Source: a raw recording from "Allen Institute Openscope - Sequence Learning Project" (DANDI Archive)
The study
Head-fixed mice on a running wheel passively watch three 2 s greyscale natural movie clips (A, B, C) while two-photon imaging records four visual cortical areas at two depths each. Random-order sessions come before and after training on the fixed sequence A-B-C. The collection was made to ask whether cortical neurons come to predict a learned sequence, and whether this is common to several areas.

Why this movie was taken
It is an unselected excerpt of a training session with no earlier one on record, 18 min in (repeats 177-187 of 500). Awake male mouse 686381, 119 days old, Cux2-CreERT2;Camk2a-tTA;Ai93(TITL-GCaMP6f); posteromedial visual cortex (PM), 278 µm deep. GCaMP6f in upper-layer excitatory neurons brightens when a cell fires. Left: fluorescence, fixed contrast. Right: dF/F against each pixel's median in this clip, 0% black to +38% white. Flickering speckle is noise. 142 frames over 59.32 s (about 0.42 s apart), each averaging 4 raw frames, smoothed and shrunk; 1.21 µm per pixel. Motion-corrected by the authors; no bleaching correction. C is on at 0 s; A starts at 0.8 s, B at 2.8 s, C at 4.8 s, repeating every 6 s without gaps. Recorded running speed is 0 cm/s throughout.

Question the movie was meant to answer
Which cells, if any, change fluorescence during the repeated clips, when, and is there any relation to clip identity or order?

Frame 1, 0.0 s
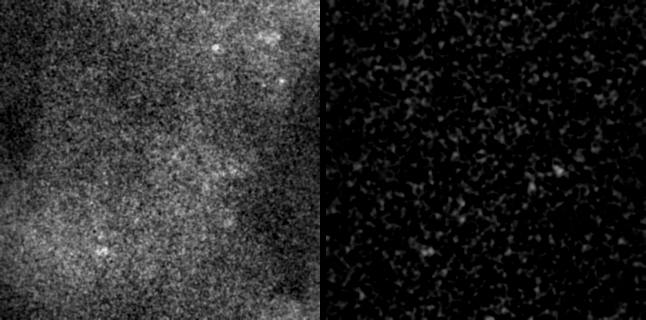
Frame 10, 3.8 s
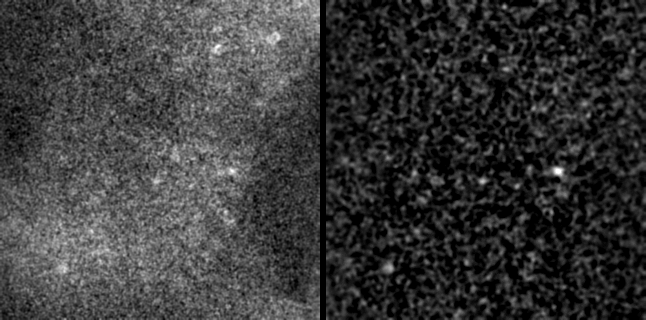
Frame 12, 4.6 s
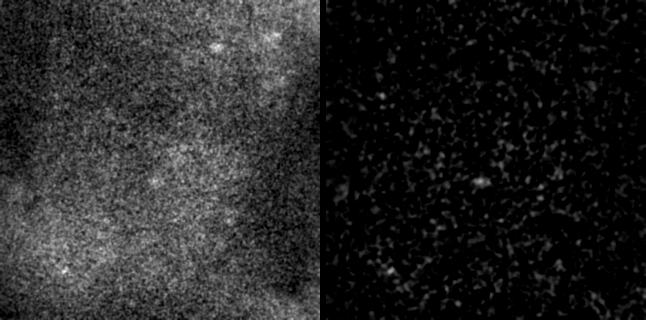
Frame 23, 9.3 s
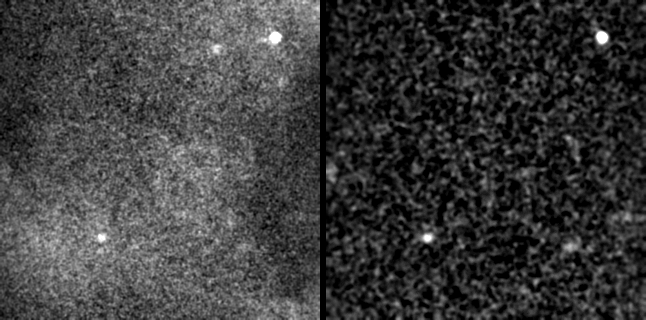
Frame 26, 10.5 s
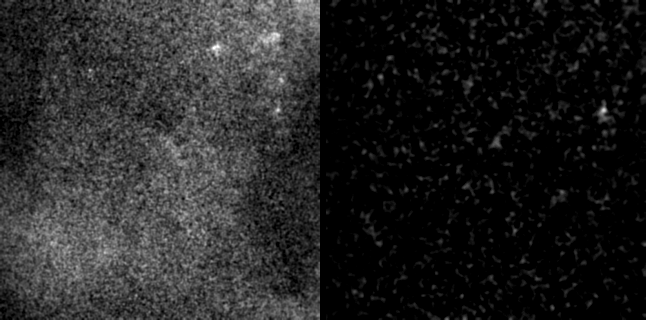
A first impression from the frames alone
Three separately active lower-left spots lie on one line, and a streak at 56.0 s spans all three. Seen: the upper spot lights at 1.7 s and, more diffusely, near 21.9 s. The middle one lights at 5.0, 9.3, 13.5 and 59.3 s, and the lower one at 0.0 and 55.5 s. They share almost the same lateral position. At 56.0 s, one image after the lower spot is bright, a narrow streak covers their full extent. The middle spot carries a short stub toward the upper one at 5.0 and 59.3 s. The notes treated these as separate neurons and the streak as an unexplained dendrite or movement. Movement is doubtful because the lower-right soma at overlapping rows stayed compact in the same image, and the central cell kept its place when different spots were active. Inference: the spots may be parts of one neuron and its in-plane dendrite with compartmental calcium events, or a line of closely stacked cells firing within one averaged image. If they are one neuron, its clip tuning and the cell count need revising.

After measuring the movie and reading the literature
Three aligned spots act separately; one unexplained streak
Three spots in a line in mouse visual cortex flashed alone in 10 of 11 events, as separate cells would, and the one faint streak over all three could be the cells firing together or a thin nerve branch nearby.

What cannot be settled comes first: the cause of the streak. Each image averages four raw frames and is smoothed, and this is a 59 s excerpt of a 50 min session. Averaging could merge three cells firing up to 0.4 s apart into one simultaneous-looking line, and smoothing could help to bridge them. The raw frames, adjacent plane and z-stack were not available.

Three spots lie almost exactly one above another in the lower-left tissue of this PM plane, within 2 px laterally and 13-17.5 px (16-21 um) apart. The first reader described them well, except that the lower spot's event at 0.0 s does not pass threshold and the middle spot's events at 29-31 s were missed. A fourth spot, 10 px to one side, fires on its own schedule, which weakens the impression of a special line.

In 10 of 11 events, one aligned spot lights while the other two stay at or below 1.3 z. Over ten middle-spot frames the upper spot averages 0.04+-0.32 z. Isolated dendritic branch events are rare in L2/3 neurons imaged with their soma (PMC6821494). Three separate cells are therefore much likelier than three compartments of one neuron, but this is inferred from independence and spot size, for these three spots only. In the same mouse about 11 um shallower, a soma-like body lit alone near the upper site; identity is unproven.

The streak at 56.0 s is real. It is in the fluorescence panel, was unmatched on a strip statistic in this movie, and was not caused by whole-frame movement: the shift was 0.2 px and a soma at the same rows kept its width. It is a single event out of 11.

Its source is open. Light at each site matches that spot's own footprint as expected for a real weak event (r 0.72, 0.65, 0.37 against 0.73, 0.60, 0.40), and the gap between middle and lower spots is nearly empty (0.9 z). These favour joint firing. Yet light between and above the spots together exceeds what three injected spots produce (0 of 540; 2 of 8520 shifted placements), favouring an added thin process. Each piece alone is weak: the two gaps are reached in 5.6% and 39% of simulations, and a box as bright as the one above appears somewhere nearby in 140 of 142 frames. All regions were chosen after seeing the frame. The stub on the middle spot is clear in 2 of 10 frames.

No comparable streak appears in five other movies. Neighbouring cells and dendrites adding false transients to a trace are documented (PMC8815790). What remains is one ambiguous instance: do not merge the three spots into one cell, and do not trust 56.0 s as a clean response of each. No paper of this dataset was found.

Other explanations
1. One neuron whose parts are U, M and Lo, with compartmental calcium events (about 7%). For: alignment, M stub in 2 of 10 frames, streak one image after Lo, shift-null chance of such a triple coincidence 1.8% (post hoc). Against: 10 of 11 events solitary at 16-21 um spacing; isolated branch events are rare in L2/3 dendrites imaged with the soma.
2. Movement or registration smear (about 3%). Against: whole-frame shift 0.2 px, compact soma at the same rows. A brief local shift inside the four averaged raw frames cannot be excluded.
3. Noise or scan artefact (about 3%). Against: single site above the strip threshold in the movie, visible in the fluorescence panel and weaker in the next image.
4. Axial movement bringing a process into focus (about 2%): correlation with the reference 0.612 against a median of 0.575, so no whole-frame loss of focus. The dip of Lo during M events (-1.0 z, lowest of 142 circular shifts) is unexplained and would be compatible with small axial shifts or with the background ring.

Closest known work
Nearest: PMC8815790 (opened): temporal unmixing of calcium traces; its Figure 1 caption shows false transients in a neuron's trace from a dendrite, the background and an active neighbouring neuron. Same: light from another source falling on a neuron's mask. Differs: other data, one neuron, no line of cells. Left as new: only this one instance, whose source is undetermined.
PMC6821494 (opened): L2/3 and L5 dendrites imaged with soma or trunk, Ai93 GCaMP6f; most dendritic transients are global, isolated branch events are rare but exist. Bears on the one-neuron rival; differs in motor cortex, sparse labelling, finer resolution.
PMC6974354 (opened): L5 V1 somato-dendritic coupling high and asymmetric; about 40% of somatic events attenuate towards the tuft. Differs: L5, much longer distances.
PMC10192216 (opened): same Cux2;Ai93 line, soma and apical dendrite ROIs, says many dendritic segments probably are independently active segments. Differs: layer 1 dendrites.
PMC12121936 (opened): grouping ROIs of one neuron by correlation. By correlation these spots (r<=0.06) would not be grouped.
PMC6664352 (abstract only): review of calcium signals in soma, axon and dendrite.

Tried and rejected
My earlier preference for a separate process (70%) was lowered after the footprint and look-elsewhere tests.
Whole-frame and row-band registration (a synthetic 3 px shift recovered as 3.1 px relative): no movement in frame 134.
Template fit with a line term: 3.5 z in frame 134, next frame 2.5 z; shares light with the spots.
Residual after subtracting three spot templates: no distinct peak, maximum 3.0 z at the edge of the search box. Against a resolved line.
Non-spot 'process' trace: 5.0 z in frame 134, 3.8 z in frame 142, which also contains the strongest M event and a raised M-Lo gap (3.2 z), so it partly measures spill from a bright spot.
Matched filter on the minimum of four segments: ranks frame 134 only seventh, because bright somata trigger it.
Dendrite control in rec_16015088: soma 3.8 z, dendrite spots 2.7-2.8 z in frame 48, near baseline in 47 and 49-51; hand-placed, and the soma affects its own baseline, so not a coupling measurement.
W rises to 1.4 z on average in M frames, probably spill from M 10 px away; not resolved.
Clip tuning: not tested; one to seven events per spot.

